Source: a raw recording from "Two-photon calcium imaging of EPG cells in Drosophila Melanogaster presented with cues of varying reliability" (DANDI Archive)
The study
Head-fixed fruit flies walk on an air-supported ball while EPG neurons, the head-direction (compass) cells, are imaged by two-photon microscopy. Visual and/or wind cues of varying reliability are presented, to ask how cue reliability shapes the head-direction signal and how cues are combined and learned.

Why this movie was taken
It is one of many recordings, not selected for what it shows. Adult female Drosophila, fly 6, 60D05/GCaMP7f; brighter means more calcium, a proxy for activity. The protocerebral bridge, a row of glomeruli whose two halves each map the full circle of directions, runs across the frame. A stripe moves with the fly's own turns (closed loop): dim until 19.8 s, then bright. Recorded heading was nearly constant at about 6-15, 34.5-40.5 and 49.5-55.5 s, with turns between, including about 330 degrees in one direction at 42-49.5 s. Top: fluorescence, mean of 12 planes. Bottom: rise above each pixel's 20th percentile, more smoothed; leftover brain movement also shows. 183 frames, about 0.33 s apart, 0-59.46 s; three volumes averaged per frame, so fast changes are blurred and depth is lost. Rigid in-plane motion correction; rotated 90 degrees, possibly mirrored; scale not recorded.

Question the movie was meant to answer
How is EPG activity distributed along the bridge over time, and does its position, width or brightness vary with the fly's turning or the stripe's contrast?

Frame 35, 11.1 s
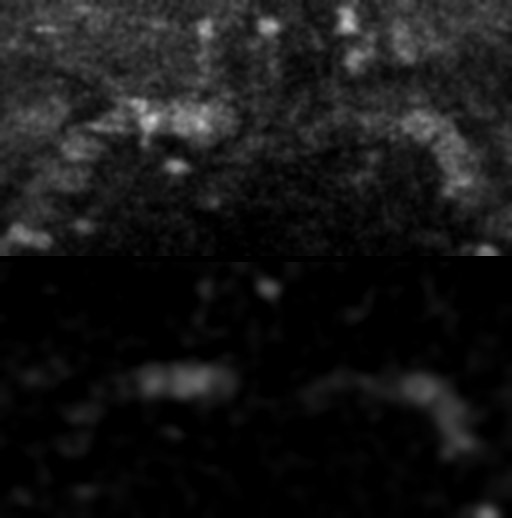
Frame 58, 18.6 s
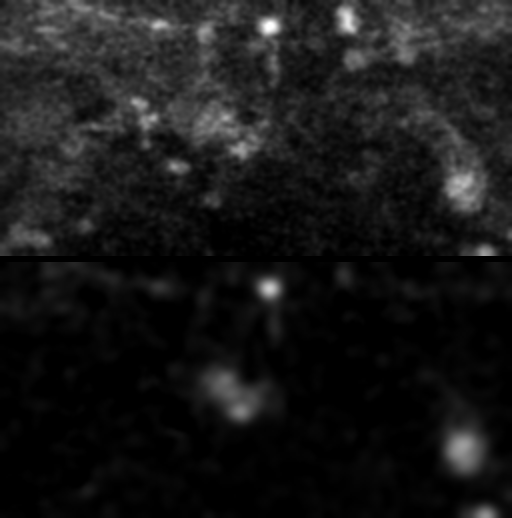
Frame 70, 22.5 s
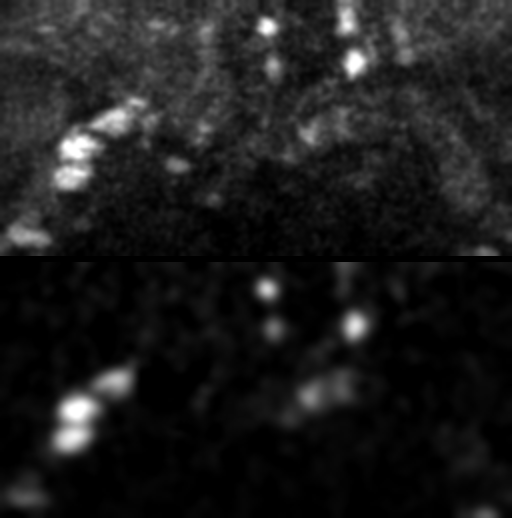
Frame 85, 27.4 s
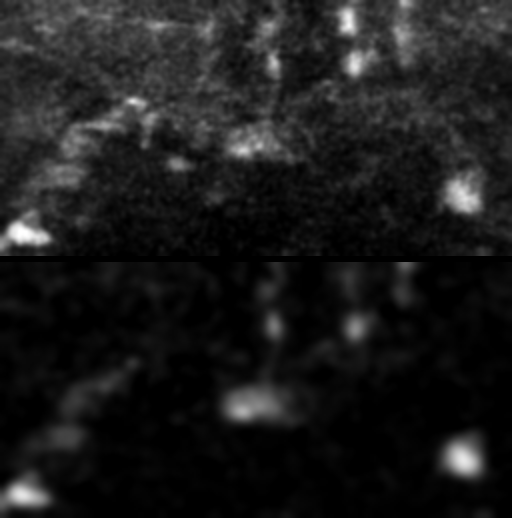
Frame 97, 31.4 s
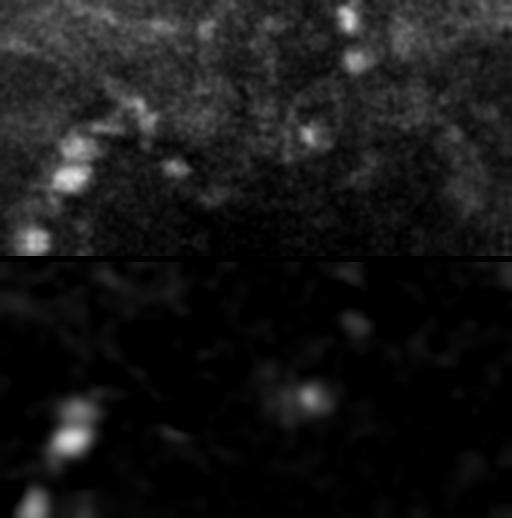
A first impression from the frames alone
The bump creeps or slips in the same map direction in two steady headings but stays put in the third. Seen in frames: at 6-10.8 s and again by 51 s, the first arm's copy moves outward with a matched shift of its partner, while at 34.5-40.5 s both copies stay in place although they dim just as clearly. New here: both displacements have the same sign, although the bump had been moving in that direction before the first and in the opposite direction before the second. Lagging after a turn therefore cannot explain both. Established: an imperfectly balanced ring attractor can drift, and ring neurons can anchor it. Inference: there may be a directional bias in PEN input, unrecorded visual correction, or a few preferred resting positions on the map. Low activity alone is not sufficient. Two events are too few to establish a bias.

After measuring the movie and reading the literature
Fly compass signal slides during two of three pauses
In two of three pauses in turning, one fly's brain compass signal slid about 30 degrees the same way although its sampled heading was constant, but three pauses in three other flies showed only small shifts the other way, so a general directional bias is not supported and the cause is unknown.

The tests that would settle the cause could not be run: heading is available only every 1.5 s, ball velocity is absent, and this fly contributes three pauses. What follows separates what is seen from what is guessed.

EPG neurons carry the fly's heading as a bump of activity, visible twice along the bridge. The bump follows recorded heading almost one to one (gain 0.97, lag 0.3 s). In two of three pauses in turning it slides the same way. From about 6 to 11 s it moves -37 degrees (95% -50 to -24), and from about 49.5 to 52 s it moves -31 (-44 to -20). In the middle pause it moves +1 (-6 to +8) though its signal falls to 0.63. Both copies agree in the two slides. In the first, glomeruli ahead of the bump brighten while those behind fade. So the reader's observation stands. The third pause is less simple than described: the bump partly returns around 54-55 s, then dips again.

The reader's negative inferences also stand. Calcium lag gives about a third of the first slide and the wrong sign in the last. Low activity is not sufficient, since the middle pause dims as much as the last. In-plane motion, dimming and saturation fail as artefacts. Averaging 12 planes hides depth, so axial movement is unlikely (background texture r about 0.9) but not excluded.

A directional bias is not established. Two equal signs arise by chance half the time, and three usable pauses in three other flies shifted +5, +5 and +13 degrees, 0 of 3 in the negative direction. The first slide continues the preceding turn and removes an overshoot of offset (111 degrees after the turn, 89-98 before), then goes past it.

I favour non-directional wandering plus catch-up, at only about 50%. Against it, changes of 31 degrees occupy just 8-17% of this fly's moving intervals, and the other flies' pauses were steadier. Unsampled turns, visual re-anchoring and an individual bias remain open.

The source passages I read call the bump stable at rest and exclude immobility from accuracy. Noorman and colleagues measured drift during standing in darkness and found it peaked at zero without preferred positions. What is left as new is two slides under a visible stripe in one fly: a small new case of a known kind.

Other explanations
1. Unsampled turns, about 0.15. Heading is given only every 1.5 s. Against: offset is displaced at several successive samples in both slides (16). Not excluded.
2. Visual re-anchoring to an earlier offset, about 0.12. For: H1 moves from 111 toward the earlier 89-98. Against: it overshoots to 68, and H3 moves away (93, 64, 31) under the bright stripe (16).
3. Directional bias, for example unequal PEN input, in this fly, about 0.1. For: both slides negative, with 95% intervals clear of zero (34). Against: H2 +1, and two equal signs occur by chance half the time. As a bias shared by flies it is contradicted by 0 of 3 (34).
4. Preferred resting positions, about 0.08. Starts near 0, 259 and 180 deg, end near 330, 260 and 150 (12, 18). Three starts fit almost any pattern.
5. Imaging or decoding artefact, about 0.05. In-plane motion and dimming were tested and fail (16, 22). Axial movement cannot be fully tested: 12 planes are averaged. Background texture before and after correlates 0.90 (H1), 0.92 (H2) and 0.89 (H3), against 0.92 for neighbouring times, and background brightness changes modestly, including in H2, which does not slide (34). Three-volume averaging blurs 0.33 s and cannot make a slide lasting 2-5 s. The 60 s excerpt limits the count.

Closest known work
PMC11537979 (Noorman et al. 2024, opened in part) is the nearest. It measures EPG bump drift between start and end of standing, on a ball in darkness (Fig. 1h,i; Extended Data Fig. 1). Drift is strongly peaked at zero, and there are no apparent preferred positions. Same: the quantity. Different: ellipsoid body, darkness, standing defined by zero ball velocity. I could not see how often its flies drifted by 30 deg. Left as new: only two slides under a closed-loop stripe, in the bridge, in one fly.
PMC5440168 (Turner-Evans et al. 2017, opened in part): bump and heading correlate 'albeit with some drift', with larger slow shifts; not a standstill measurement under a stripe.
PMC12321575 (source, opened in part): offset variability; immobility excluded.
PMC10060160 (mouse HD drift): abstract opening only, not opened.

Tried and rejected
Four normalisations and separate arms gave the same negative signs for H1 and H3. Deconvolution at tau 0.3-1 s left the early slides (16); larger tau inflated noise. Dimming, in-plane motion and lag as sole causes were rejected (16, 22, 30). My first null, which included the pauses (22), was replaced by one that excludes them (34); it weakened the claim that the slides are ordinary. My claim of a full H3 recovery was withdrawn. Searches found nothing closer (20, 21, 26, 27, 31, 32, 33).

